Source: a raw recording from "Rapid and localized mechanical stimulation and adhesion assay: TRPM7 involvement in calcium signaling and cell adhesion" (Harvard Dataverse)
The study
The authors vibrate a glass probe on the gel beside human umbilical vein endothelial cells (HUVECs) and image calcium. One series varies the gel coating; the other compares siRNA against the ion channel and kinase TRPM7 with non-targeting siRNA.

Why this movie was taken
It is one of many single-field recordings collected to compare conditions; it was not chosen for what it shows. TRPM7 siRNA was given 2 days earlier; the cell is on a fibronectin-coated 20 kPa polyacrylamide gel at 37 C. Left: DIC. Right: same field, YPet/ECFP ratio of the Cameleon calcium sensor (higher = more calcium), log colour scale: blue 1.5 or less, cyan 2.0, green 2.7, yellow 3.7, red 5 or more. Brightness follows sensor fluorescence; colour in dim areas is unreliable. Widefield, 40x; about 0.4 µm per pixel (inferred). 25 unevenly spaced frames over 550 s: frames 1-6 every 30 s (0-150 s), frames 7-17 about 4-10 s apart (250-310 s), then every 30 s. The stimulus (about 207 Hz, probe 6 µm from the cell edge, then lifted) fell in the unfilmed gap between frames 6 and 7; probe position was not logged. No bleach or drift correction.

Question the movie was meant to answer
Does the calcium ratio in a TRPM7 siRNA-treated cell differ before and after the stimulus, and if so where and when?

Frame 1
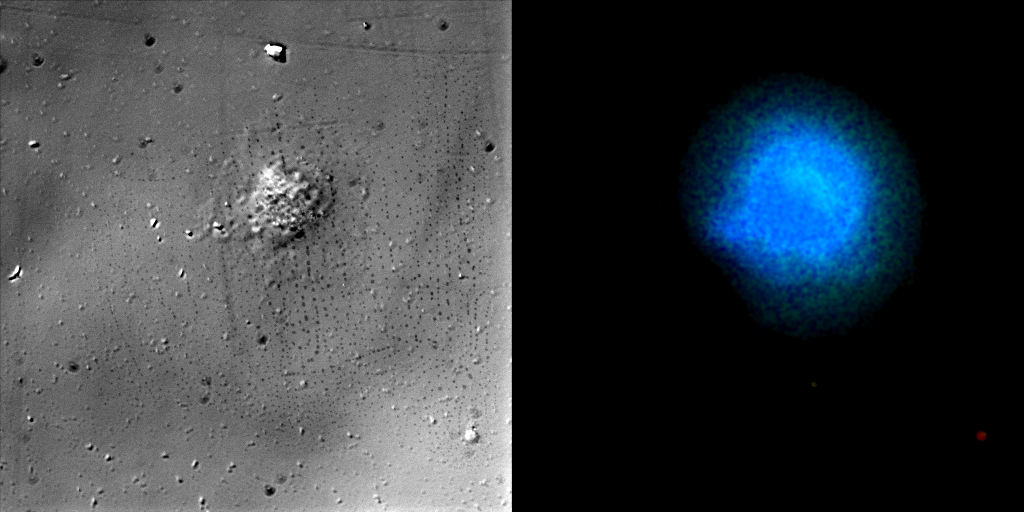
This is a single human endothelial cell, of the type that lines vessels and reads mechanical force, gripping a fibronectin-coated gel, presumably through integrins coupled to its actin cytoskeleton. Endothelial cells normally hold cytosolic calcium near 100 nM: pumps export it or load it into the endoplasmic reticulum, so opening membrane channels or store IP3 receptors can raise it within seconds. TRPM7 is a calcium- and magnesium-permeable channel fused to a kinase that, in other work, acts on myosin II. The siRNA should have lowered it, though nothing here shows how much protein remains. The coming vibration will strain the gel and test whether this cell still raises calcium when its adhesions are pulled.

The cell is now at rest. Its Cameleon ratio is low, about 1.75, through the thick body and the short extension at one side, with no hot spot or wave. An oblique patch within the body reads about 5% higher, possibly the nuclear region rather than a calcium release. In DIC the body is a granular mound packed with organelles or vesicles. Around it the cell probably spreads a thin, smooth lamella: moderate sensor signal reaches well beyond the mound and ends near faint edge relief. The round, dimmer halo outside that is probably out-of-focus light, so its ratio says little. One frame cannot exclude slow or intermittent activity.

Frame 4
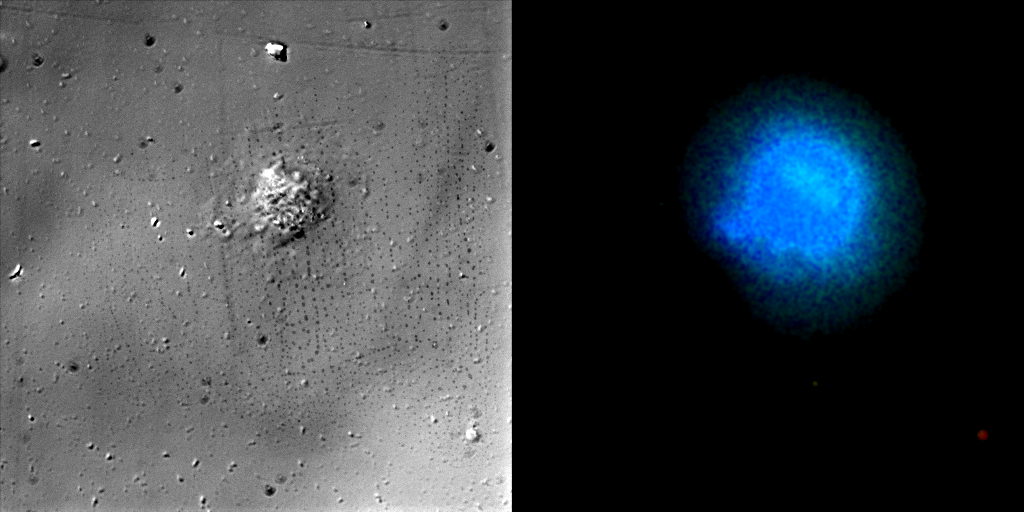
The cell holds its calcium at rest: influx and leak from the stores appear balanced by pumping, since the Cameleon ratio stays below about 2 in the body and side extension across all four time points, with no wave or spreading rise. The slightly higher central patch stays in the same place throughout. This weakens the idea of a calcium release, which would normally spread or be pumped away within this time, and favours a fixed cause such as the nuclear region or cell thickness.

The granules in the body rearrange slightly while the outline and extension hold their place, probably from organelle transport or small movements of the cell surface, although a small focus shift could contribute. The cell therefore neither retracts nor spreads visibly. With TRPM7 presumably reduced, this gives a quiet baseline but does not show what the channel contributes at rest without a control cell. Frames about 30 s apart could still miss brief, local calcium events.

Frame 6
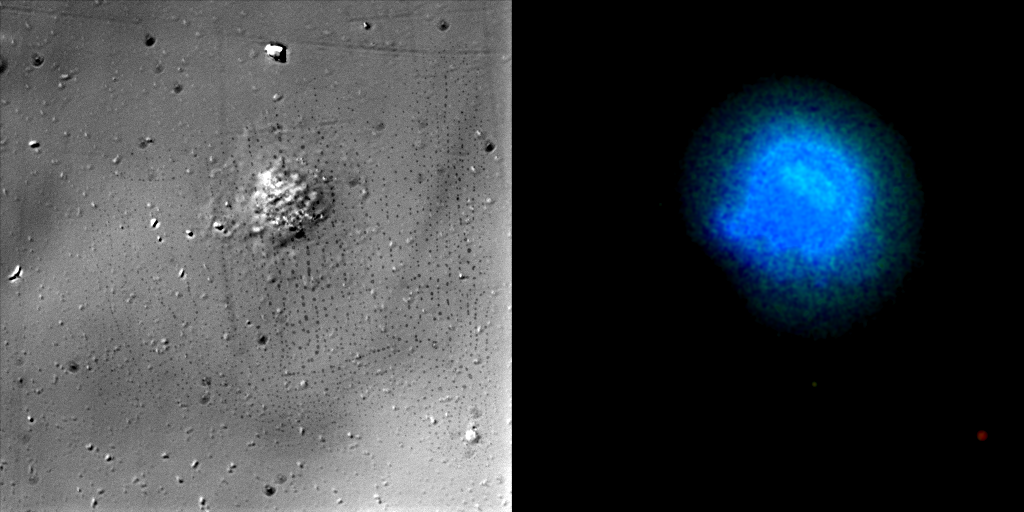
The cell stays in calcium balance: the Cameleon ratio remains near 1.74 in the body and below 2 in the side extension, with no wave or lasting rise, and the small differences between frames are no larger than noise. By the recording schedule this is the sixth and last frame before the vibration, at about 150 s of real time, so the resting baseline is now complete.

The slightly higher central patch keeps its place and oblique shape, again favouring a fixed cause over calcium release. I would qualify the earlier thickness explanation, because a ratio should largely cancel thickness; imperfect background correction or a different sensor environment around the nucleus is likelier. The body's granules rearrange slightly again. The cell as a whole neither spreads nor retracts, but along one side of its thin margin small folds ruffle and creep about 1 µm inward over the baseline, so a little edge remodelling is already under way before any stimulus.

A later rise would stand out against this baseline, but the unfilmed gap could hide one that starts and recovers during stimulation.

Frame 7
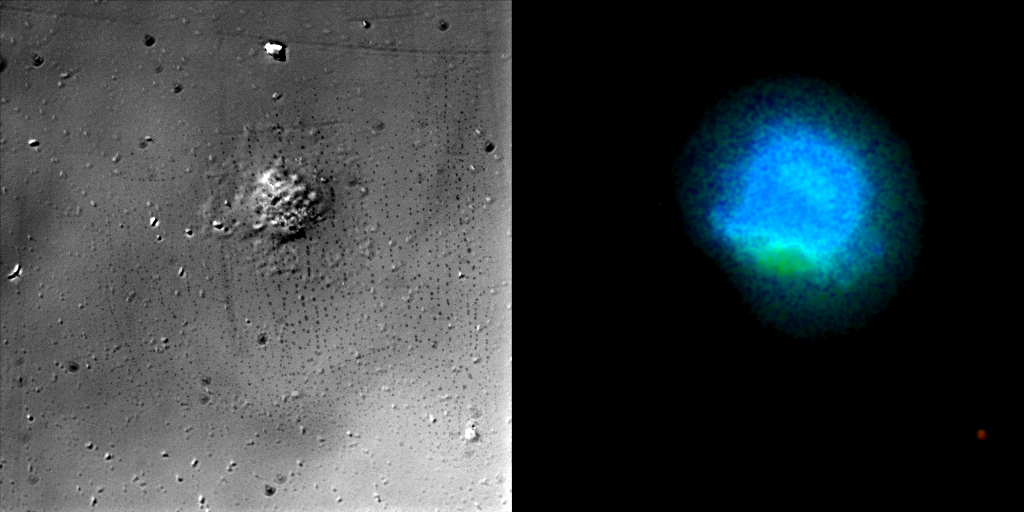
The cell now has a local calcium rise, the first departure from its quiet baseline. By the recording schedule this is frame 7, about 250 s in real time and after the vibration, with 100 s unfilmed. The Cameleon ratio reaches about 2.3, from 1.75, in a patch roughly 25 by 15 µm on the thin margin beside the granular body, and grades away to a rise of only 1-2% at the far side. Calcium diffuses and is pumped away within seconds, so so steep a gradient suggests entry there that is still under way or has only just stopped, probably through stretch-activated channels or a small membrane tear, with store release possible. In untreated HUVECs vibrated on similar gels, 80% of cells responded globally and 20% only near the probe (PMC3203865), so a local response alone does not point to TRPM7 loss.

The responding side was probably the stimulated one: small particles on the gel have been swept from a strip that runs outward from this margin, and elsewhere they stay in place. In DIC the lamella on this side is freshly folded, and its outermost fold lies about 2 µm further in than before, suggesting strain or local contraction. If TRPM7 was depleted, the cell can still raise calcium without its full complement. Whether this patch is just beginning or is left from a larger response is unknown.

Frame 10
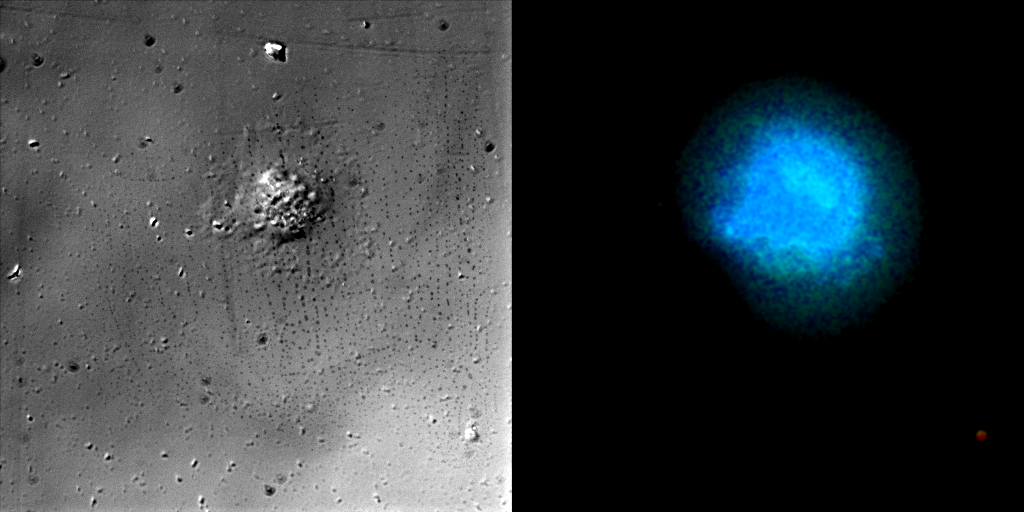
The cell is clearing its local calcium rise partly by spreading it: as the patch collapses, the rest of the cell gains a little. By the schedule frames 7 to 10 span only 14 s, from 250 to 264 s. The patch falls from a ratio of about 2.25 to 2.03 and then 1.90, losing half its excess in about 5 s. Over the same seconds the far side climbs slightly, from 1.76 at rest to about 1.80-1.82, and the central patch and side extension rise too. The response is passing from a steep hot spot to a shallow, cell-wide elevation of about 4%, with the responding margin still 9% above rest. This smooth levelling looks like diffusion of calcium, or of sensor that has bound it, away from one source; no steep self-renewing wave crosses the body, so store release was not recruited strongly across the cell in the filmed period.

Entry at the margin must have largely stopped, probably because channels closed or a small tear resealed. The body keeps its sensor signal, which argues against a large, persistent tear. The surface folds remain as the hot spot fades, so they do not depend on it, and the cell shows no large retraction or spreading. Clearance has clearly begun after TRPM7 siRNA, but the channel's share of the rise remains unknown.

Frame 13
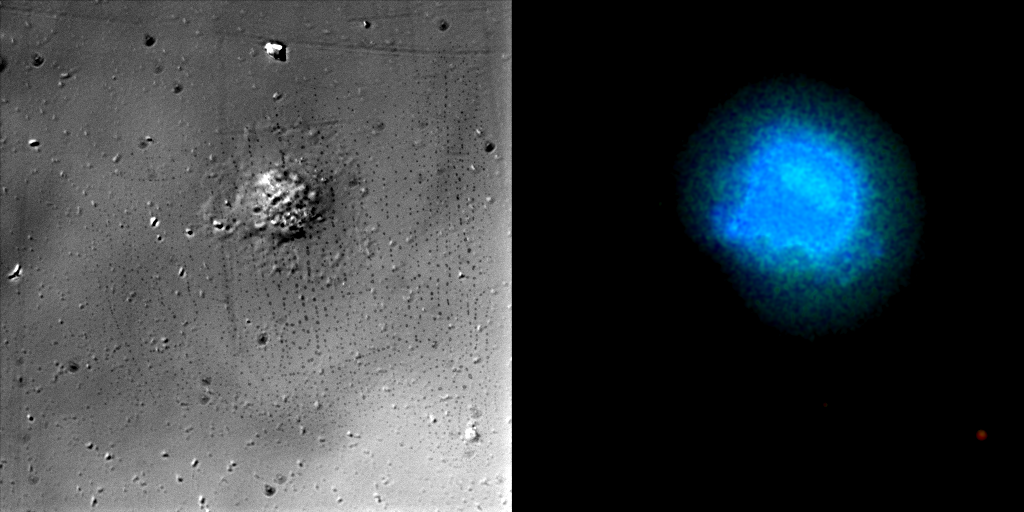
The cell now clears its calcium slowly and is not yet back at rest. By the schedule frames 11 to 13 run from 269 to 282 s. The responding margin drifts from a ratio of about 1.90 to 1.86, against 1.74 before the stimulus, and the body as a whole from 1.80 to 1.785, so a shallow cell-wide elevation persists half a minute after filming resumed. A fast fall followed by this slow tail would fit quick redistribution of calcium away from its source, then pumping together with unloading of calcium buffers or of the sensor itself. A small residual leak at the margin could also prolong it.

The stores and membrane channels show no renewed release or strong entry, so the stimulus has not set off oscillations so far. The oblique central patch keeps its small offset over its surroundings while both decline, which supports a fixed cause around the nucleus. The surface folds persist, and those on the responding side creep inward by a fraction of a micrometre, so the lamella there is slowly being drawn in without visible detachment.

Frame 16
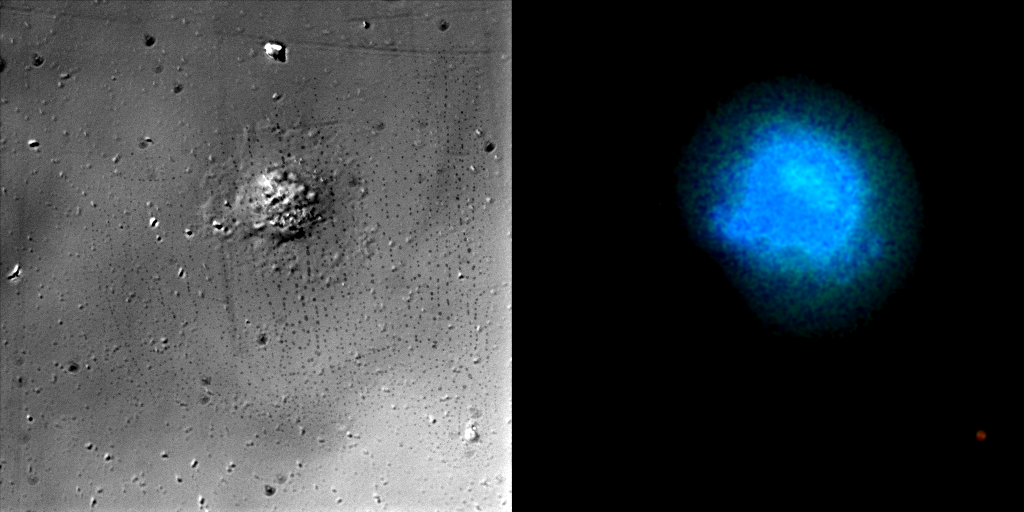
The cell continues its slow calcium recovery. By the schedule frames 14 to 16 run from 287 to 301 s. The responding margin falls from a ratio of about 1.86 to 1.82, and the whole cell sits near 1.78, still about 2% above its resting 1.74. Removal therefore continues to exceed entry, but only slightly, as expected when little free calcium is left for the pumps and buffers are still giving up theirs. The margin shows no rebound. The sampling here is close enough to make a cell-wide second wave unlikely, though brief local events could still slip between frames.

The oblique central patch is unchanged, and the body's granules shift only slightly, as they did before stimulation. The folds on the responding side persist and keep creeping inward, about 1 µm in total since filming resumed, while the other margins hold still. Slow actomyosin tension in the strained part of the lamella would explain this, though the baseline already showed a little creep. Recovery is proceeding after TRPM7 siRNA, but this does not show whether the channel shaped the response.

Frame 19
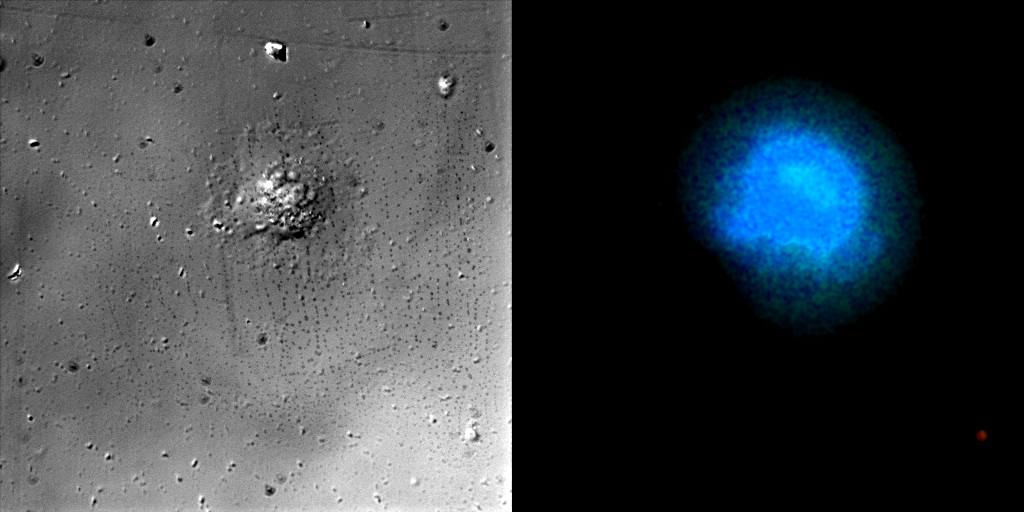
The cell brings its calcium back to rest as sampling returns to about 30 s spacing. By the schedule frames 17 to 19 run from 310 to 370 s. The responding margin falls from a ratio of about 1.80 to 1.76 and the whole cell reads 1.76, within about 1% of its resting value, so full recovery took roughly a minute and a half to two minutes after the rise was first seen. There is no sign of a delayed second phase, such as store refilling driving lasting calcium entry, though brief events could be missed.

As calcium settles, the cell begins to pull in its thin margin. From about 340 s folds along the flanks away from the responding side start moving inward, by about 2 µm on the most active of them, while the responding side continues its slower creep; particles on the gel stay put and equally sharp, so this is neither drift nor focus. Myosin drawing on actin in the lamella, with adhesions at the edge letting go, is the likely process. It follows the calcium rise by about a minute and a half, so the rise could have primed contraction but is not needed to sustain it. The body does not round up.

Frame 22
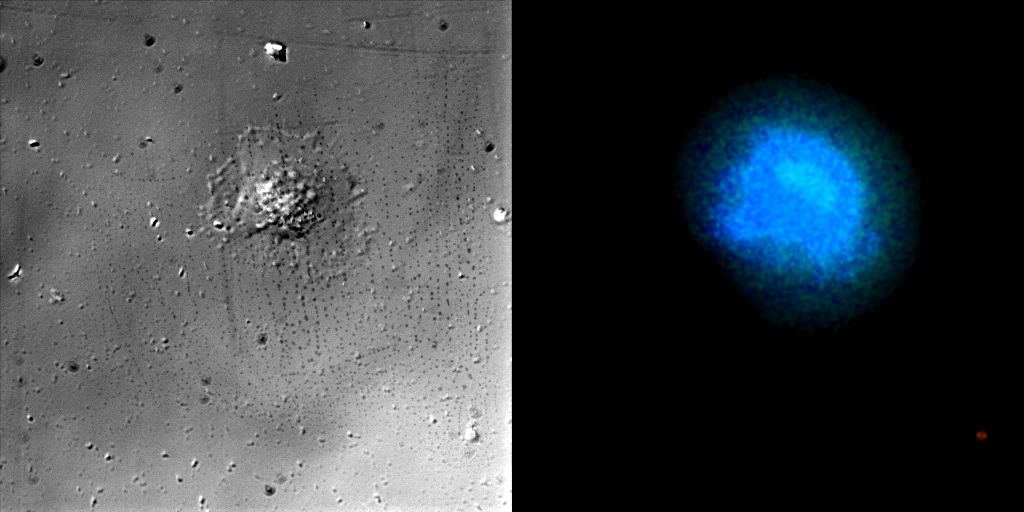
The cell retracts its thin margin while calcium stays at rest. By the schedule frames 20 to 22 run from 400 to 460 s, and the Cameleon ratio holds near 1.76 with no rebound at the margin that responded earlier. The faint outline of the lamella sharpens into a ridged border around most of the cell, and since 370 s this border has moved inward by about 1.5-3 µm along several flanks, roughly 1-2 µm per minute. Along one flank a tapered strand stays anchored at its outer tip as the edge withdraws around it, as a retraction fibre does when a single adhesion holds.

Gel particles keep their sharpness and place, so focus and drift do not explain the movement. The bright area of the sensor over the body grows by a few per cent without a change in ratio, which would fit cytoplasm thickening as the lamella is gathered. Actomyosin contraction together with loss of edge adhesion is the likely cause. No calcium rise accompanies it at 30 s sampling. Neither the vibration, the earlier calcium rise nor TRPM7 loss can be named as its trigger without matched controls.

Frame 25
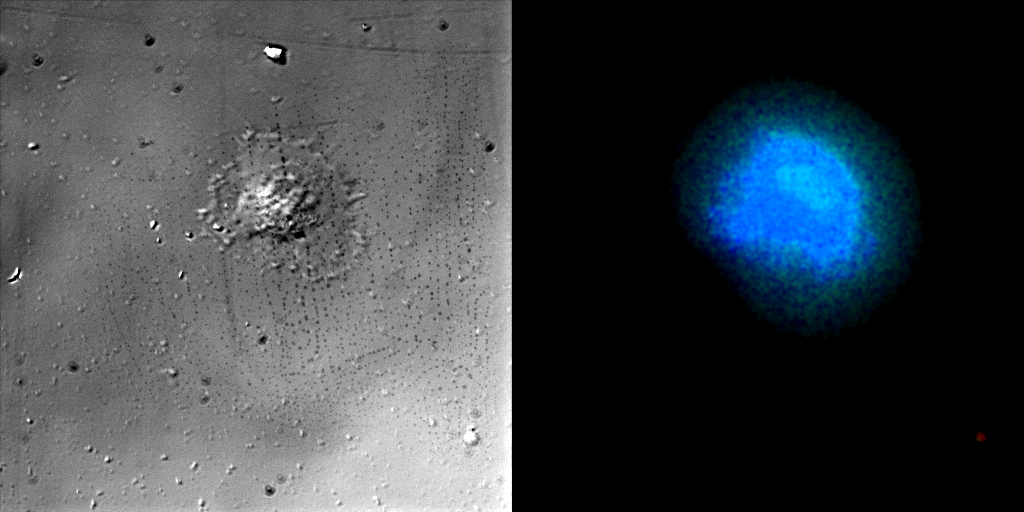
The cell ends the recording at calcium rest, still drawing in its edge. By the schedule frames 23 to 25 run from 490 to 550 s. The Cameleon ratio ends at 1.74, the value it had before stimulation, and the margin that responded earlier shows no rebound.

The ridged border moves inward more slowly now, by up to about 2 µm along its flanks, and breaks into short, separate folds; since 370 s the total is about 3-5 µm on those flanks and 1 µm on the responding side, which had moved earlier. Short spikes left pointing outward from one flank look like retraction fibres. Near the side extension small rounded bulges appear at the edge instead, so withdrawal is not uniform. Myosin pulling on a lamella that releases some adhesions and keeps others would give this pattern. The body's granules merge into coarser, elongated relief, as would fit the thick cytoplasm being reshaped with it.

Overall, this siRNA-treated cell showed a local calcium rise after the stimulus, lost most of it within about 10 s and cleared the rest over roughly two minutes, and then partly retracted. Onset and true peak were unfilmed, and TRPM7's contribution needs control cells.

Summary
Endothelial cells keep cytosolic calcium low by balancing leak and entry against pumps, so a brief opening of channels, stores or membrane can raise it within seconds. This TRPM7 siRNA-treated cell held that balance before stimulation, with a Cameleon ratio near 1.74 over 0-150 s. At 250 s, after the unfilmed vibration, the ratio reached about 2.3 in a patch on the thin margin beside the granular body, grading to a rise of only 1-2% at the far side. The patch lost half its excess in about 5 s and most of it by 259 s, while the far side rose slightly, so the excess partly spread through the cell. A shallow cell-wide elevation of about 4% then faded and was nearly gone by 340-370 s. No regenerating wave, oscillation or second rise followed up to 550 s.

The lamella changed shape more slowly. The responding side was freshly folded at 250 s and crept inward at about 1 µm per minute. From about 340 s the border also withdrew along several other flanks, by about 3-5 µm between 370 and 550 s, leaving strands that look like retraction fibres, while calcium returned to rest.

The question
Largely answered for this cell. The ratio differs transiently after the stimulus. Frames 1-6 (0-150 s) show a quiet baseline; frame 7 (250 s) a local rise at one margin; frames 8-10 (255-264 s) its collapse and spread; frames 11-17 (269-310 s) a slowly fading elevation, strongest at the same margin; frames 18-25 (340-550 s) values within about 1-2% of baseline. Onset, true peak and any wider early response fell in the gap between frames 6 and 7. The probe was not logged, but small particles were swept from a strip of gel running outward from the responding margin and stayed in place elsewhere, which supports that side as the stimulated one.

One cell, without confirmed knockdown, cannot reveal TRPM7's contribution. Of two non-targeting recordings from the same dataset, one rose across the whole cell from about 1.7 to 3.8 and the other showed no clear rise; of three more TRPM7 siRNA cells, one rose modestly, mostly at one end, and two showed essentially none. In untreated HUVECs 80% of responses were global and 20% local (PMC3203865). This cell is compatible with a weakened response but also with ordinary variation.

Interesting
First, the calcium rise starts steep and local, then levels across the cell. Entry may have been too small to recruit IP3 receptors widely: in other work, emptying the stores, blocking phospholipase C or inhibiting myosin light chain kinase each turned most global responses local (PMC3203865). It could instead be the remnant of a larger response. Confidence is high for the local start and shallow spread, low for mechanism. Image continuously through vibration, remove external calcium or block IP3 receptors, and add a membrane-impermeant dye to detect tears.

Second, the cell retracts its edge one to five minutes after the calcium rise is seen. Calcium-primed myosin activity, strain on adhesions, altered TRPM7 kinase signalling or unrelated spontaneous remodelling could each cause this; stable TRPM7 silencing in HUVECs left actin fibres similarly organised (PMC10052067), so knockdown alone is not an obvious explanation. I am confident of the inward movement and unsure of its cause. Film labelled actin and adhesions in unstimulated and control-siRNA cells, with and without myosin inhibition.

Third, an oblique patch in the body reads about 5% higher before and after stimulation. It could be the nucleus with a different sensor environment. Its persistence is clear, its identity uncertain. A nuclear stain and ratio calibration at fixed calcium would test this.

